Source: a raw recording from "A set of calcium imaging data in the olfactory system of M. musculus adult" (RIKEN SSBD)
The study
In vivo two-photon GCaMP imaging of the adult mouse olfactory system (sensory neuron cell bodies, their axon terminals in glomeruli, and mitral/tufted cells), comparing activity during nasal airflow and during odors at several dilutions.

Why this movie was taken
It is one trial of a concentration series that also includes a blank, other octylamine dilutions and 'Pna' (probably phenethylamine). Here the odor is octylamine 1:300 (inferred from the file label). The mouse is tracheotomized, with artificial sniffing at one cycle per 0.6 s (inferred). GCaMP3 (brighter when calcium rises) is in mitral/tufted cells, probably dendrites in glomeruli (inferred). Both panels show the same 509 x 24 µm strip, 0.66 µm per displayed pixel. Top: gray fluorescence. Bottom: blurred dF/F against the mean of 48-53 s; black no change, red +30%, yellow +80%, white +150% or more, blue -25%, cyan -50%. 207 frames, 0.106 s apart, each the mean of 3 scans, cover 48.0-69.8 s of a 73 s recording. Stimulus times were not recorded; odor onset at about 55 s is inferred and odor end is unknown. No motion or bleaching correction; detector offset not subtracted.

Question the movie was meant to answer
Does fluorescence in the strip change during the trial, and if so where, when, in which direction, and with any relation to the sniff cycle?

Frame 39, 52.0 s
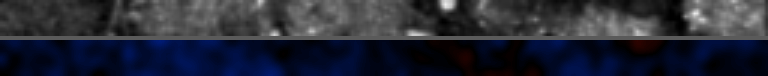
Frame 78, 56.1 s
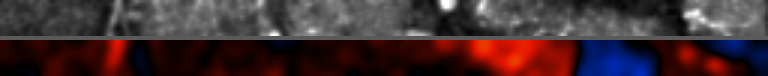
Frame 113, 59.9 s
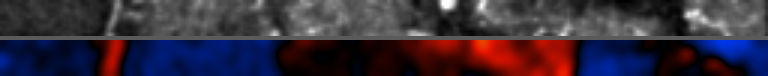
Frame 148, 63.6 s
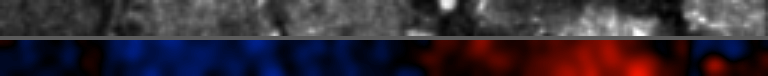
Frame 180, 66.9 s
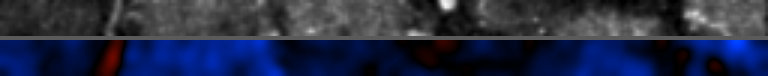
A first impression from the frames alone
Neighbouring territory is suppressed through the odor response, then strongly excited as that response ends. Seen: the territory is below its baseline mean from about 56 s to 61 s, with a sharp border against its excited neighbour. It then rises to about 26% at 61.8 s, with shrinking sniff-paced peaks until about 64.7 s. Both territories are active together at 61.7-61.8 s before the balance tips. Known: mitral/tufted glomeruli can be excited at intermediate concentrations and suppressed at higher ones, and suppressed output often accompanies reduced glutamate input. Inference: the falling odor tail may pass back through this glomerulus's exciting range, helped by the weaker-dilution trial (1:2700) in which it is excited. Rebound from inhibition is the alternative. If the concentration reading is right, the decay of one odor pulse reads out a non-monotonic tuning curve within one trial.

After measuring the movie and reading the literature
Glomerulus silenced by an odor fires afterward
In one patch of one mouse's smell centre, output that drops during an amine odor overshoots for about two to three seconds after the odor appears to end, in three of three trials where it dropped; the cause is untested.

Tests that would decide the cause could not be run: no odor trace, no intermediate octylamine dose, no repeats and no receptor-input imaging. One available test came out against the reader's strongest claim. If offset replayed a fixed concentration tuning curve, the neighbour's activity should predict the territory's in both octylamine tails. It does not: at similar neighbour activity (about +20%), the territory is +10% after 1:2700 but +28% after 1:300. Recent history matters, or one of the two adapts.

What is seen is solid. Mitral and tufted cells carry the bulb's output. At octylamine 1:300 a 53 um territory (B) that normally follows each sniff falls to 19% below baseline during the odor, then overshoots to +30% and decays over about five sniffs. The pixels that brighten are those that follow the sniff at rest and darken during odor. Alias-free fits, another baseline and point sampling give the same answer, and the small image shifts do not track the swap.

Across five movies of this one strip, B is suppressed in three and overshoots in those three: +30% (octylamine 1:300), +16% (Pna 1:900), +11% (Pna 1:300). The last is barely above the blank's +8%. Blank and octylamine 1:2700 show neither phase. The reader's see-saw fails: A is as active at 1:2700, where B is excited, and nearly silent under Pna, where B is most suppressed.

Why B overshoots remains open. For the falling-odor idea: weak octylamine excites B in a similar pattern, recovery is slower after stronger Pna, and overshoot was smaller where suppression was deeper. Against it: the history dependence, a blank that itself raises B about 10%, no matching transient at onset, Pna overshoots without a known exciting dose, and uninformative sniff timing. For rebound or release: both odors do it, and territory L1 bursts at odor end in four of four odor trials. Against a general rebound: the end glomerulus is suppressed in two of two octylamine trials and never overshoots. I put the falling tail at about 40%, rebound or release at 35%, airflow or vehicle drive at 15%.

The record reports none of this, and the source paper could not be found or read. Non-monotonic mitral/tufted glomeruli are established (PMC11908152), as are OFF responses in bulb neurons (PMC3578271). What is left as new is a single case: one output glomerulus that changes from suppression to overshoot at the end of an odor pulse. It is a clean example of a known kind, in one territory of one mouse.

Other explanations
1) Rebound or release from inhibition, about 35%. For: 3 of 3 suppressed B trials overshoot, with two odors; history dependence in the octylamine tails; territory L1 (x 150-250) also bursts at odor end in 4 of 4 odor trials (peaks +55, +26, +114, +95%). Against: not a general consequence of suppression. Whole-strip scan: the end-glomerulus window (x 720-744) is suppressed in 2 of 2 octylamine trials (-16%) and stays below baseline; the far-left window (-18% at 1:2700) only returns to +2%. Deeper suppression did not give more overshoot.

2) Unmasked airflow or vehicle drive, about 15% as main cause, probable contributor. For: B follows each sniff at rest; the blank raises B about 10% and L1 up to 54% per cycle at about 56-62 s, so the blank is not neutral. Against: B in the blank is at most +8% after 61.5 s versus +30%. For Pna 1:300 (+11%) this rival is hard to exclude.

3) Lateral inhibition from A, about 5%. Against: at 1:2700 A is as active (+56 versus +52%) while B is excited; under Pna A is only +5 to +11% while B is most suppressed; both are high at 61.9 s. Inhibition from elsewhere remains possible.

4) Motion, focus, bleaching or processing, about 5%. Averaging 3 scans and 5-6 frames per sniff cannot create the reversal: alias-free fits, two baselines and point sampling agree. The 48-53 s baseline plus slow drift shifts levels by about 3%, and B ends below baseline in all five movies (-3 to -18% at 66-69 s), so drift would work against an overshoot. Excerpting starts at 48 s, so earlier history is unseen.

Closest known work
Nearest: PMC11908152 (passages read), 2-photon imaging of mitral/tufted glomeruli in awake mice. Nearly half are increasing-then-decreasing with concentration; some go from strongly excited to suppressed. Same: dose-dependent reversal in the same structure. Differs: separate trials; the passages read report no offset overshoot. Left as new: the within-trial change from suppression to overshoot in one output glomerulus, as a single case.

PMC3578271 (passages read): OFF and inhibited responses in juxtaglomerular neurons; OFF latency follows stimulus duration. Same: offset-locked rise. Differs: other cells, no suppression-then-burst in output neuropil.

PMC6397952 (passages read): mitral/tufted cells signalling concentration decrements. Differs: spikes, concentration steps.

PMC8059884 (passages read): suppressed mitral/tufted calcium usually comes with reduced glutamate; its reference list includes Balu and Strowbridge on mitral rebound discharge (not opened).

PMC3610170 (passages read): offset responses in awake mice from sniff bursts; unlikely here because sniffing appears externally paced (period 0.598 s).

PMC5890244, PMC4219419, PMC7335155: passages read, no matching offset result.

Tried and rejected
Static tuning curve: came out against it (A-matched tails of the two octylamine trials disagree). General rebound of anything suppressed: end glomerulus 0 of 2, far-left window 0 of 1. See-saw driven by A: rejected by 1:2700 and Pna. Light spread from A into B: rejected for the burst (far and near parts +32 and +34%); at 1:2700 some spread is possible, since the dF/F profile falls from +42% at the border to about +20%. Sniff lag as marker: a longer window gave +23 ms, 3-cycle windows +7 to +11 ms, inconclusive. Frame aliasing and baseline choice: no effect on the result. Octylamine 1:900: not openable.

